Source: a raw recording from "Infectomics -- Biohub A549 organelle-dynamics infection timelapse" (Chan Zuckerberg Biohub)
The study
Live A549 human lung adenocarcinoma cells carrying a fluorescent organelle reporter are imaged in 3D over time on Mantis, a combined label-free and light-sheet microscope, without virus or after Zika or dengue virus infection. With this marker, 12 uninfected and 12 dengue fields are listed.

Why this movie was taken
It is one of many fields collected to follow organelles during infection; nobody chose it for what it shows. Dengue virus was added at MOI 5. Top panel: TOMM20 (mitochondria, green), an archive projection that may not span the cells' whole depth, shown with gamma 0.7 and fixed contrast; the brightest parts can saturate. The viral sensor (magenta) shows only background in this well, so these cells appear to lack it, and no channel reports which cells are infected. Bottom panel: label-free phase of the same field, one plane. 33 frames, 28.3 min apart, from 3.5 to 18.58 h after infection (taking the archive's time as the first frame); 0.178 µm per pixel, so about 151 µm across. Bleaching, drift and focus are not corrected. Fields of one well may overlap.

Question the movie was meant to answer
Do the distribution, shape or brightness of mitochondria, or the look and behaviour of the cells, change over these hours after dengue virus is added, and do they differ from uninfected controls?

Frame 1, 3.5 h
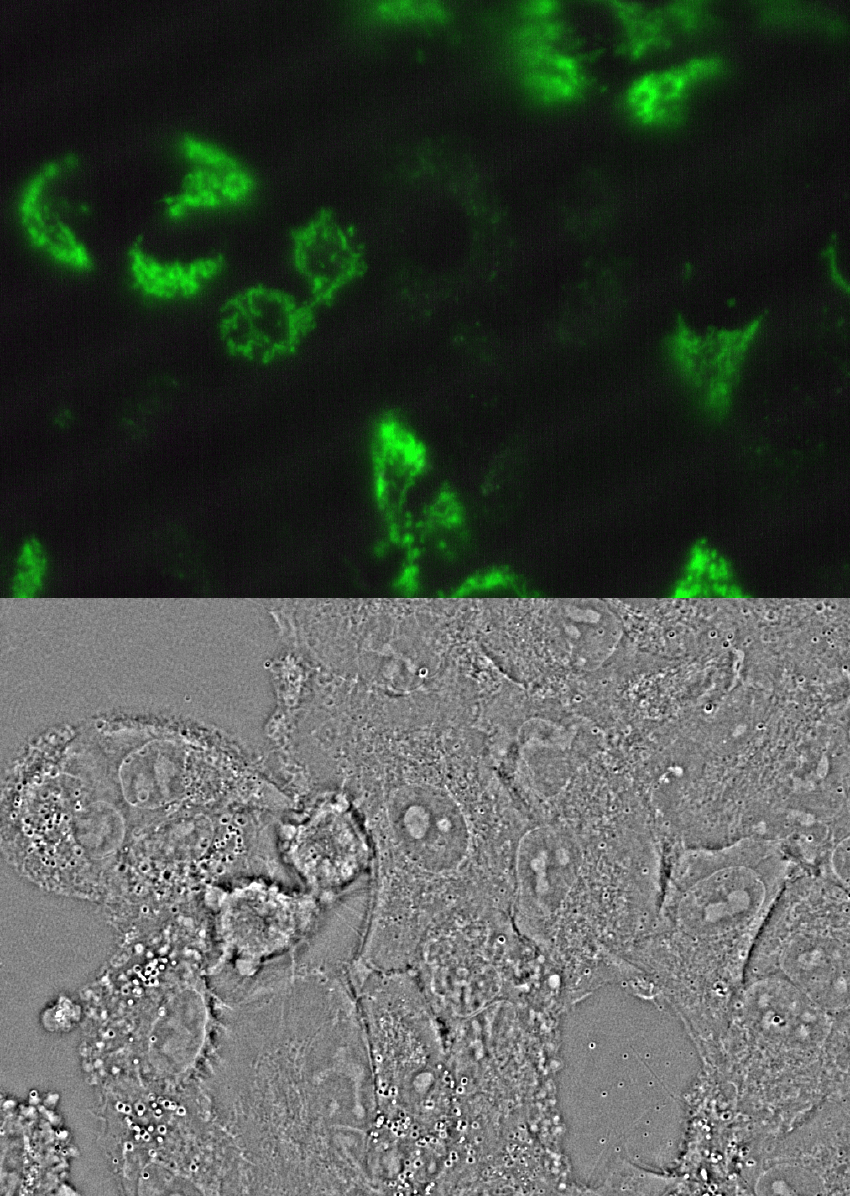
These A549 cells, a lung adenocarcinoma line with alveolar type II-like features, form a patchy epithelial sheet with open gaps. TOMM20 is a receptor of the outer-membrane complex that admits proteins into mitochondria, so the reporter outlines the network that cells continually remodel by fusion, fission and transport along microtubules. Dengue enters by endocytosis and copies its RNA on remodelled ER membranes. In other work its proteins have been reported both to elongate mitochondria and to cleave mitofusins, while blunting innate signalling from them. The experiment asks whether such changes emerge here.

At 3.5 h most cells look healthy: they lie flat, with smooth nuclear outlines and prominent nucleoli. Bright cells pack mitochondria into crescents beside the nucleus, while neighbours with intact phase structure are nearly dark, so the reporter level probably varies between cells and brightness does not measure mitochondrial mass. Several cells hold clusters of refractile vesicles, perhaps lipid droplets or lamellar bodies.

Two rounded, ruffled cells are probably daughters finishing cytokinesis: thread-like mitochondria ring each dark centre, where the nucleus would be reforming, and a narrow labelled strand joins them. So at least one cell was dividing after virus addition. At this stage viral protein should be scarce, and nothing here identifies an infected cell.

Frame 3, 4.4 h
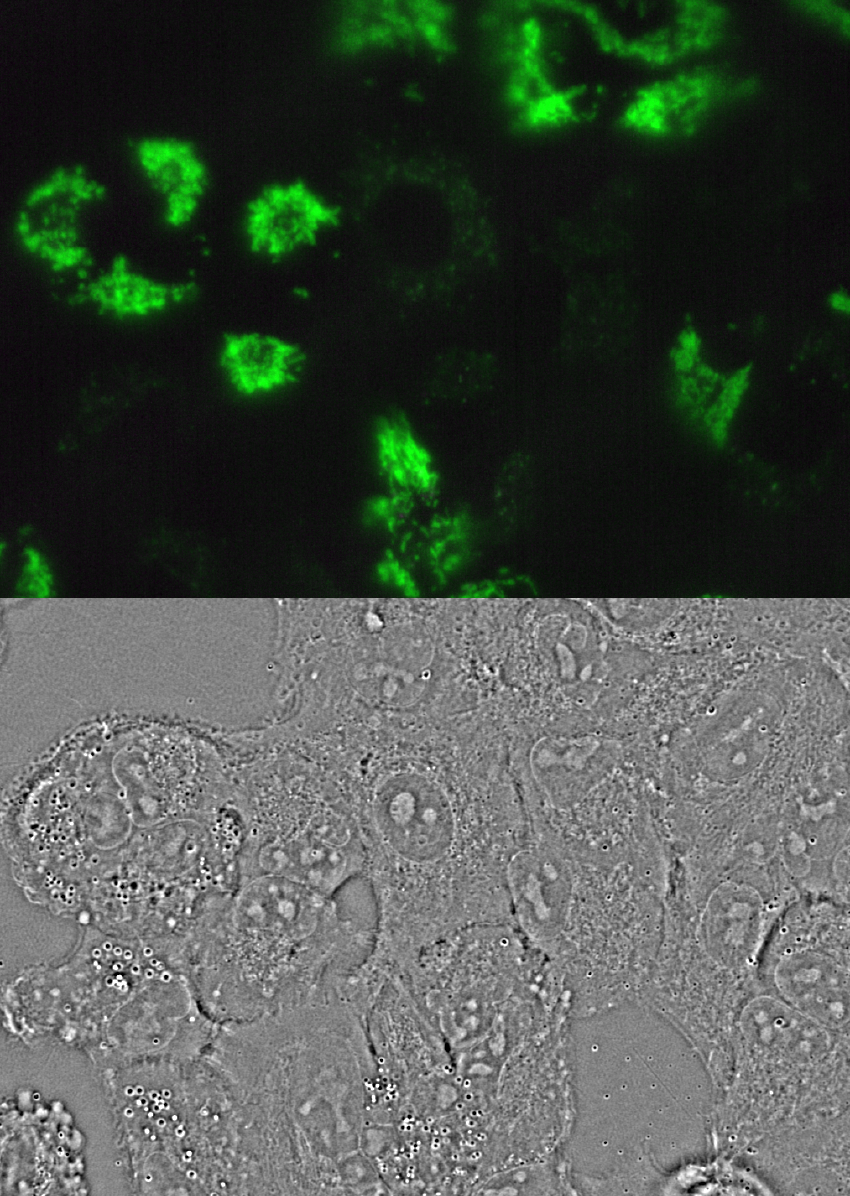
The two daughters have left mitosis and are rebuilding interphase architecture. By 4.0 h they had lost their ruffled, rounded form and flattened against neighbours. This is fast, probably driven by relaxing cortical tension and renewed adhesion. By 4.4 h each has a nucleus with several small nucleoli, as expected when ribosomal transcription restarts. Their thread-like mitochondrial rings have become compact clusters with short radial projections, on the sides of the two nuclei facing away from each other. Microtubule motors probably gather them around each centrosome. The TOMM20 strand between them breaks into a few fragments, so mitochondrial continuity is lost, though abscission itself is not resolved. The clusters look brighter probably because mitochondria are packed closer or lie better within the imaged depth, not because TOMM20 was newly made.

Beside the lower gap, a cell has drawn up into a rounded, refractile body, perhaps retracting or entering mitosis. Elsewhere mitochondria shift modestly around nuclei. Nothing here points specifically to dengue.

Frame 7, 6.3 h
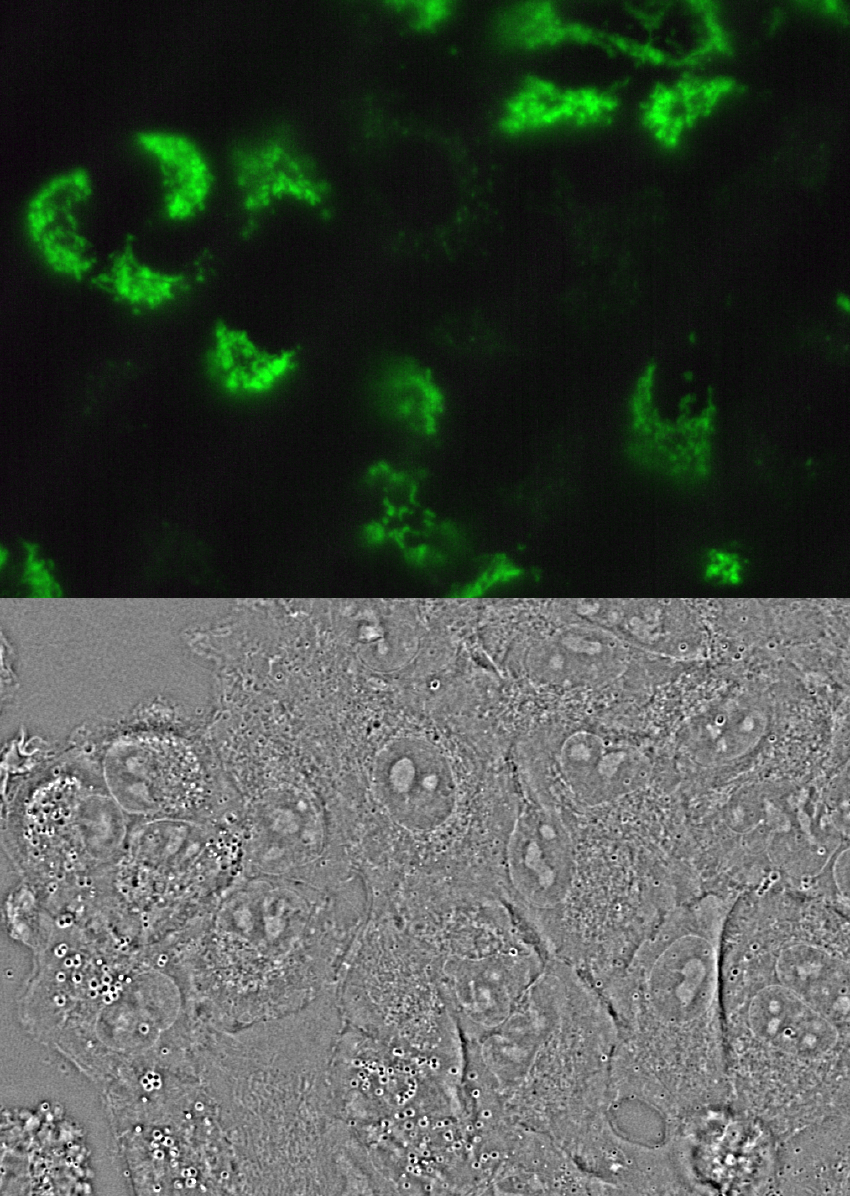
The sheet is spreading into its open spaces, closing most of the lower gap to a small oval by 6.3 h, mostly after 4.9 h; its upper-left edge also advances. A cell bordering the lower gap moves inward, carrying its nucleus, while its mitochondria form a cup on the nucleus's gap-facing side. Protrusion and crawling, probably actin-driven, would explain this; an actin purse-string could contribute but cannot be seen.

The two daughters remain flat and their tight radial clusters loosen, the lower becoming a perinuclear crescent and the upper a looser, dimmer mass, consistent with mitochondria redistributing along interphase microtubules. Dimming there and in the central cells comes with blur, so position in depth may explain it.

The rounded body beside the gap, fully in view from 5.4 h, has a rough, bleb-like surface and clumped TOMM20 and does not divide, making death or detachment more likely than the mitosis suggested earlier. One such cell cannot be attributed to dengue.

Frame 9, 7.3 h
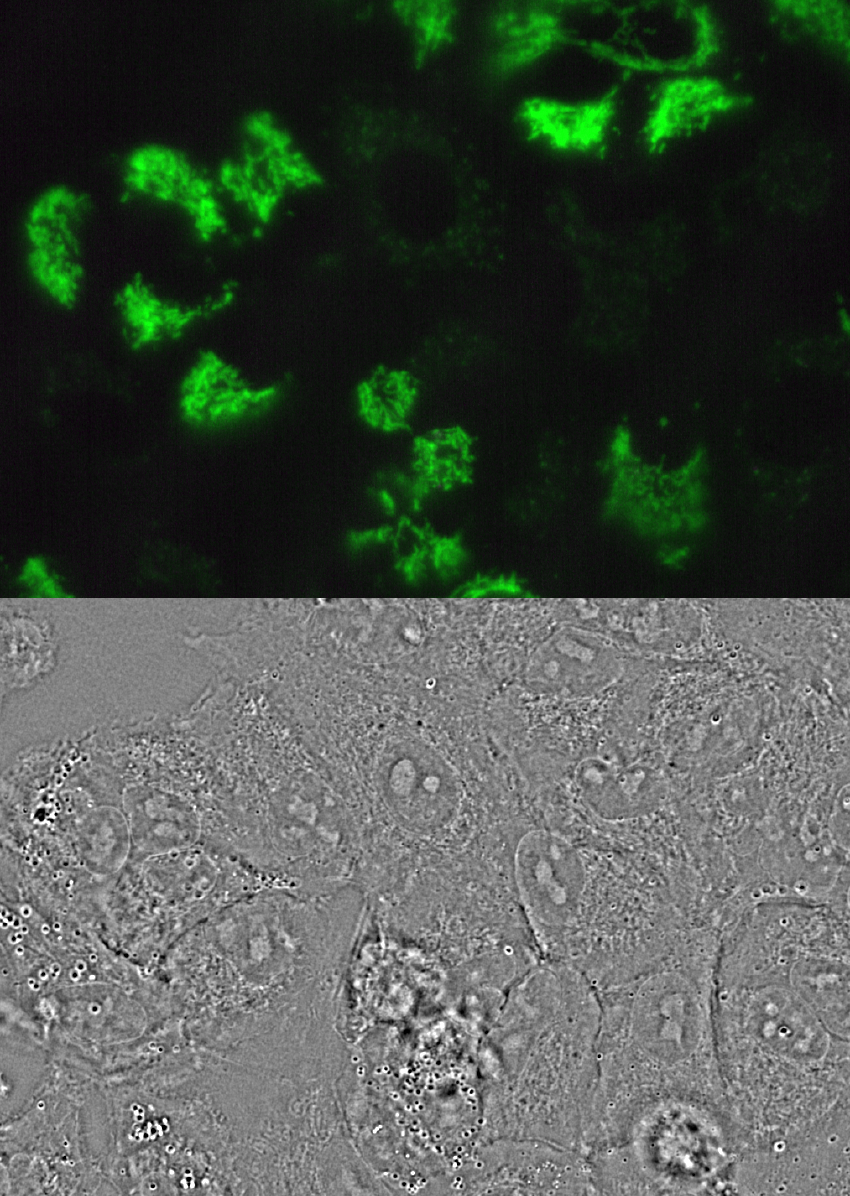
A second cell divides, showing that at least part of this culture still completes mitotic exit about 7 h after virus was added. At 6.3 h its mitochondria lay in a blurred cluster to one side. By 6.8 h it has rounded up, tethered by retraction fibres to its old footprint, with short mitochondrial threads filling the cell body. Rising cortical tension and loosened adhesion probably drive this; fission around mitosis, known from other cells, would help share mitochondria out. By 7.3 h two ruffled bodies each hold a compact TOMM20 cluster of similar size, so cytokinesis is far advanced, though abscission is unresolved.

The blebbed body shifts toward the oval gap, which is closed or covered by it, and its TOMM20 clump is lost from the imaged depth, fitting detachment or death. The sheet spreads further into the left-hand gap. The earlier upper daughter's network sharpens and brightens again, supporting depth rather than lost TOMM20 as the cause of its dimming. Nothing separates infected from uninfected cells.

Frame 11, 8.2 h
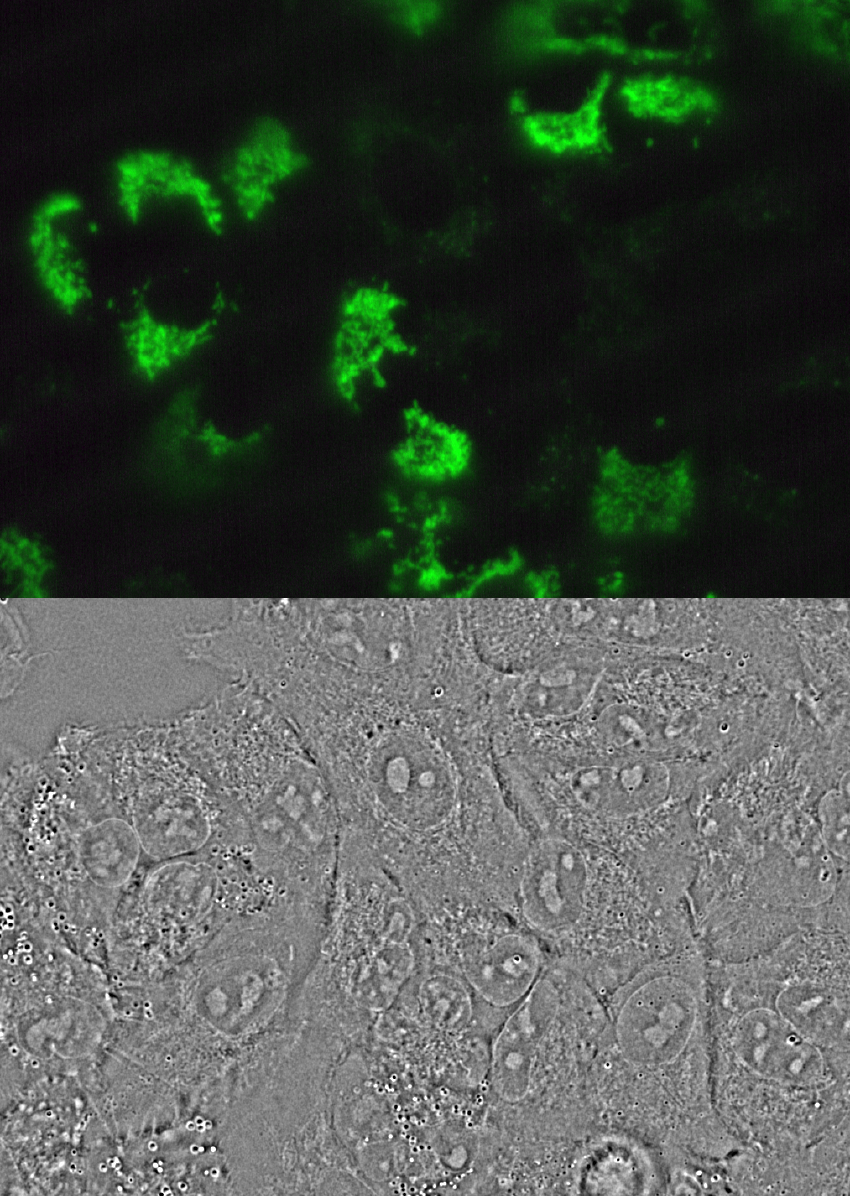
The second pair of daughters completes mitotic re-entry into interphase, upper cell first. By 7.7 h the upper daughter has flattened while the lower is still partly rounded, with a compact TOMM20 cluster; by 8.2 h both lie flat with small nuclei and visible nucleoli. As they move apart, a fragmented TOMM20 strand stretches between them at 7.7 h and is gone by 8.2 h. Mitochondria caught in the intercellular bridge were probably drawn back into each cell, though abscission remains unresolved. Both clusters then broaden, with thick projections from the upper and a compact cup beside the lower nucleus. In other human cells, mitochondria ride growing microtubule tips outward at this stage through Miro and CENP-F [PMC4538849], which would explain the spreading. The tempo, under an hour, resembles the first division.

Beside them, the first division's lower daughter loses its sharp network into a haze, yet keeps a smooth nucleus and clear nucleoli, so its mitochondria more likely left the imaged depth than lost TOMM20. Its sister, at the upper-left edge, stays sharp, so the two daughters now differ in position or thickness. The blebbed body slides toward the field's lower edge. No dengue-specific change is evident.

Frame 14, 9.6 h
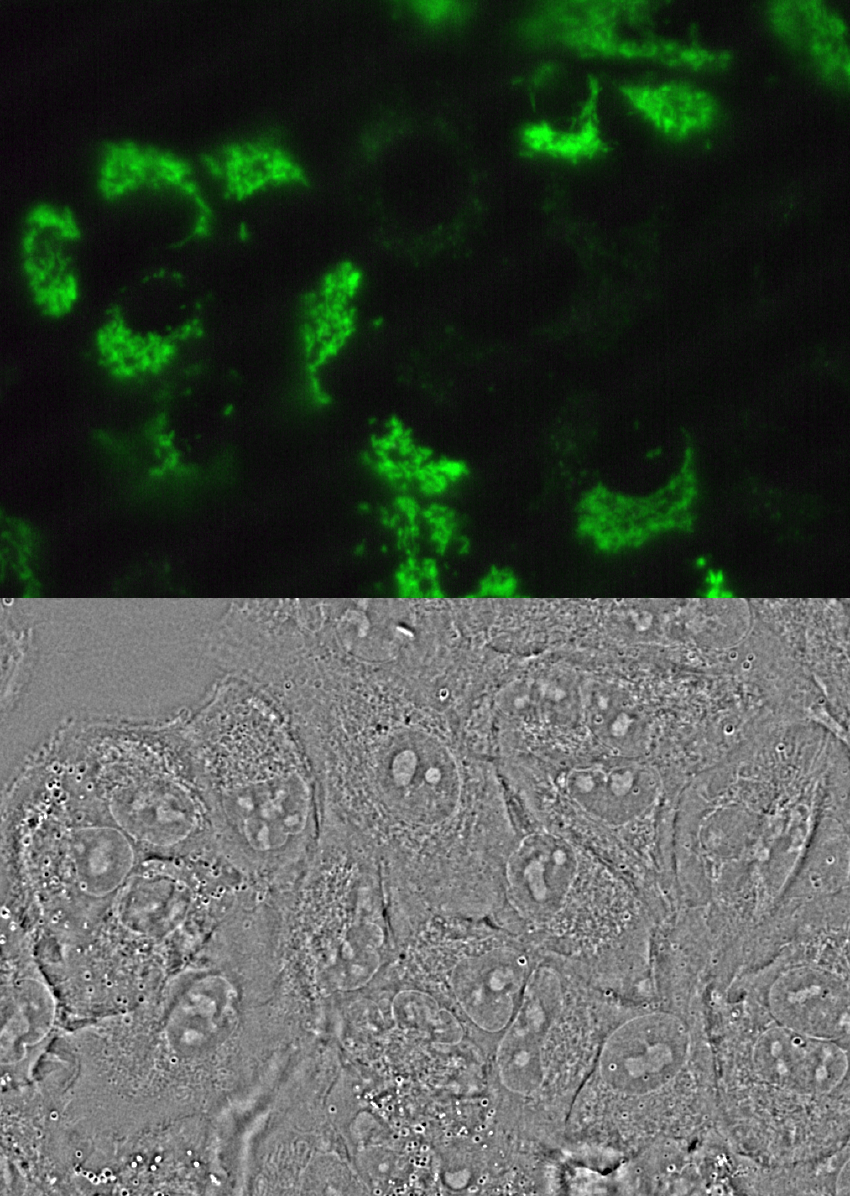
The sheet is rearranging more than spreading: cells slide, elongate and reorient their mitochondria, while the edge facing the upper-left gap gains no measurable ground. The latest daughters keep maturing. The upper one narrows, and its mitochondria lose their sideward projections and align into a spindle-shaped mass by 9.6 h; the lower one's compact cup opens into a looser network. Both fit organelles following microtubules as each cell takes on its interphase shape.

The first division's lower daughter, hazy since 8.2 h, shifts its nucleus several micrometres away from the second pair, and the nuclear outline narrows with nucleoli still distinct. From 8.7 h a ridge, probably a membrane fold or ruffle, rises behind it, so the cell may be contracting or crawling. Thickening would explain why only a few of its mitochondria stay sharp, supporting the depth reading.

Near the lower right, one cell's mitochondria gather from a broad block into a sharper crescent below the nucleus; its brightening could be depth. The blebbed body sits half out of view at the lower edge. No shared mitochondrial fragmentation or elongation suggests a dengue response yet.

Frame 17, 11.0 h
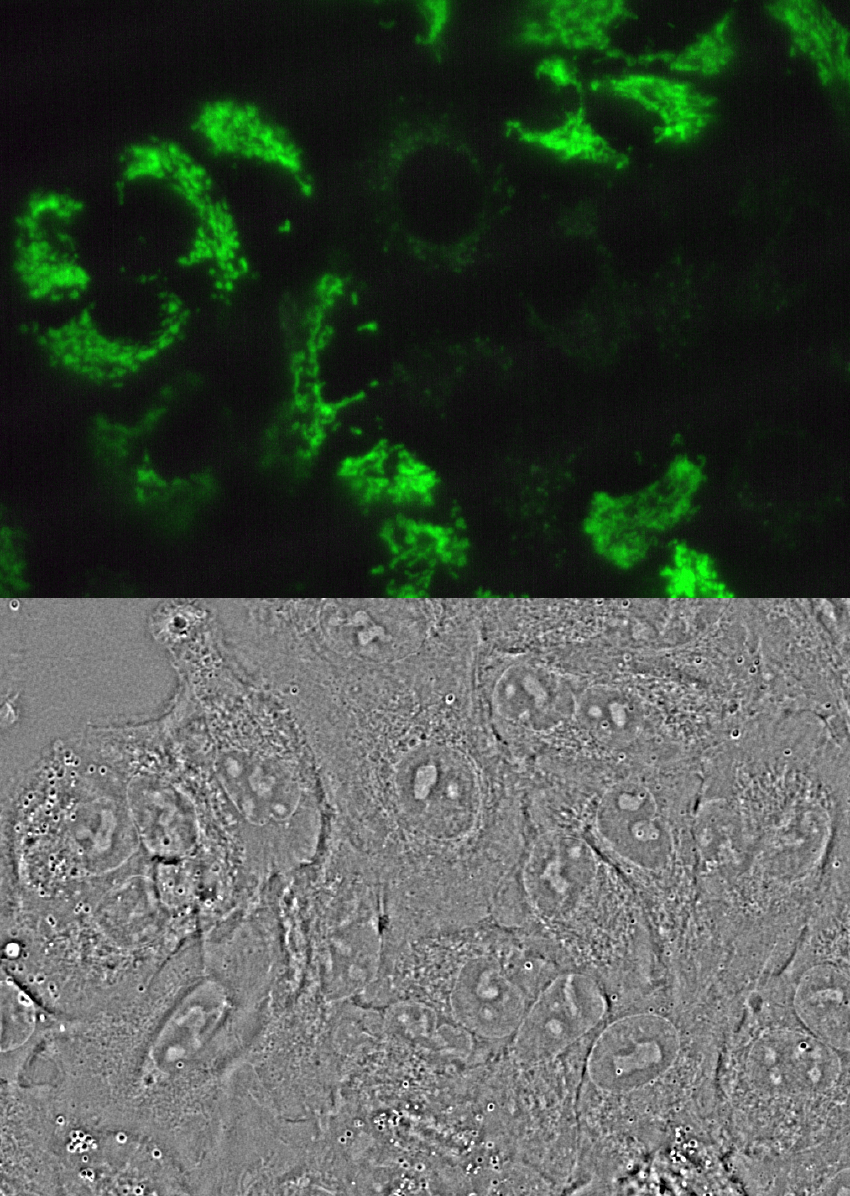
The cells beside the upper-left gap are tightening into a compact group, while their neighbour, the first division's upper daughter, pushes outward. Three nuclei crowd together, mostly by 10.6 h, and their mitochondria form outward-facing arcs; in the uppermost of the three, the cap swings from above the nucleus round to one flank. Junctional pulling and actomyosin contraction probably bring the cells together, with the mitochondria carried along as nuclei and microtubules reposition.

After 10.1 h the daughter at the edge extends a protrusion roughly 10 µm into the gap, tipped by a refractile ruffle. Its mitochondria stay near the nucleus, so this looks like local actin-driven exploration rather than whole-cell advance. Its sister instead narrows into a spindle around a drawn-out nucleus, so two cells from one division now behave quite differently.

The upper daughter of the second division thins its mitochondrial mass into a looser network, with a side branch by 11.0 h. Mitochondria in the upper-left group look shorter and more separate, but sharper focus could reveal them, tubules persist in other cells, and similar beads occur in uninfected fields, so this is weak evidence for fission or a dengue effect. The blebbed body, followed along the lower edge since 5.4 h, moves back into view with little TOMM20 of its own; the bright mitochondria beside it belong to an attached, vesicle-filled neighbour.

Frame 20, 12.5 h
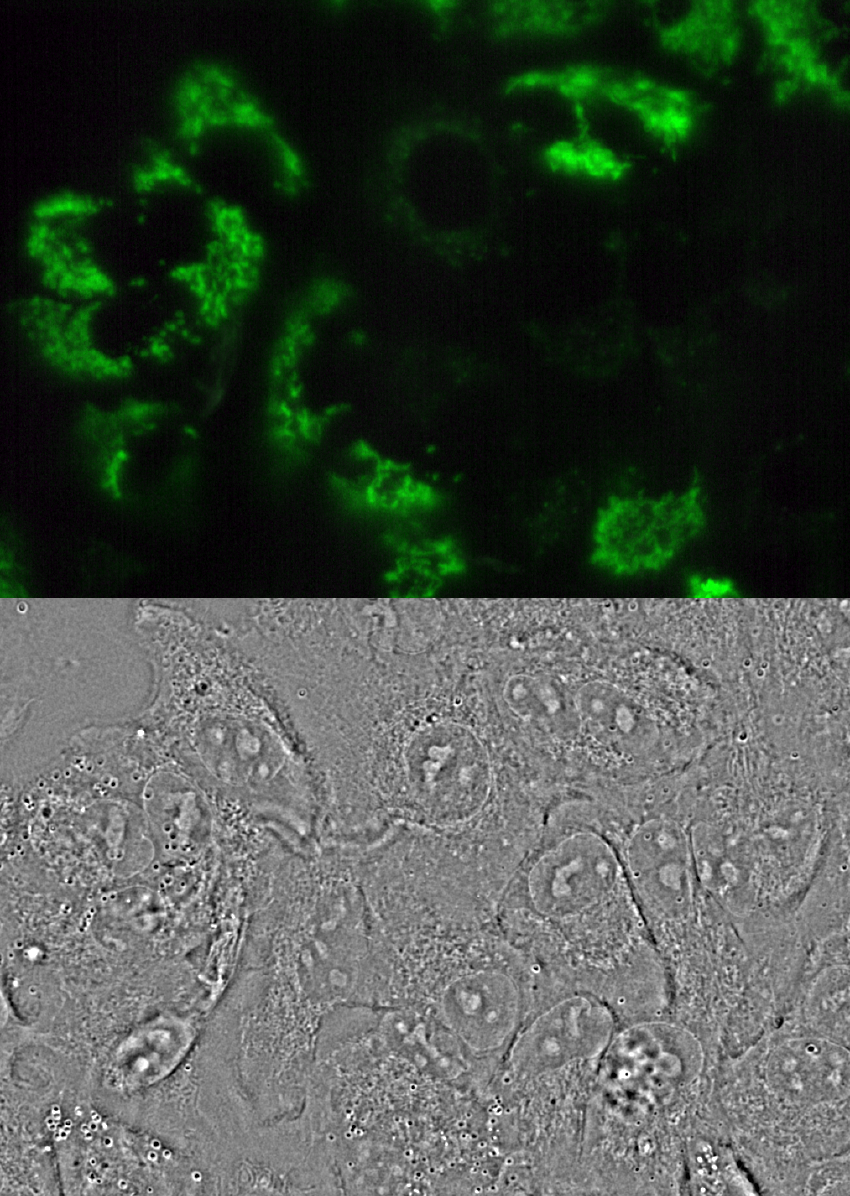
The first division's upper daughter, at the upper-left gap, turns exploration into movement of its body. Its refractile tip disappears by 12.0 h and the protrusion broadens, while its nucleus shifts about 5 µm toward the gap and its mitochondria extend that way. This updates my 11.0 h view of purely local exploration. Behind it, between 11.5 and 12.0 h, a refractile fold roughly 35 µm long forms along the boundary with its central neighbour, probably a dorsal ruffle or membrane buckled by their relative movement.

In the crowded group, the second cell gathers its mitochondria onto one flank of the nucleus. The arc over the nucleus thins by 12.0 h, leaving a separate cluster by 12.5 h, which suggests transport rather than general fragmentation. Broad softening prevents a fair judgement of mitochondrial length, and the background falls at about this time in uninfected fields too, so dimming here is not biological.

At lower right, the blebbed body, now rounded and dense, leaves the lower edge and comes to overlie a neighbour's nucleus by 12.5 h. It keeps little or no TOMM20 of its own, as expected of a corpse or loose dying cell, and could be resting on the sheet or being engulfed; it does not identify infection. The neighbouring mitochondrial crescent opens into a broad mesh.

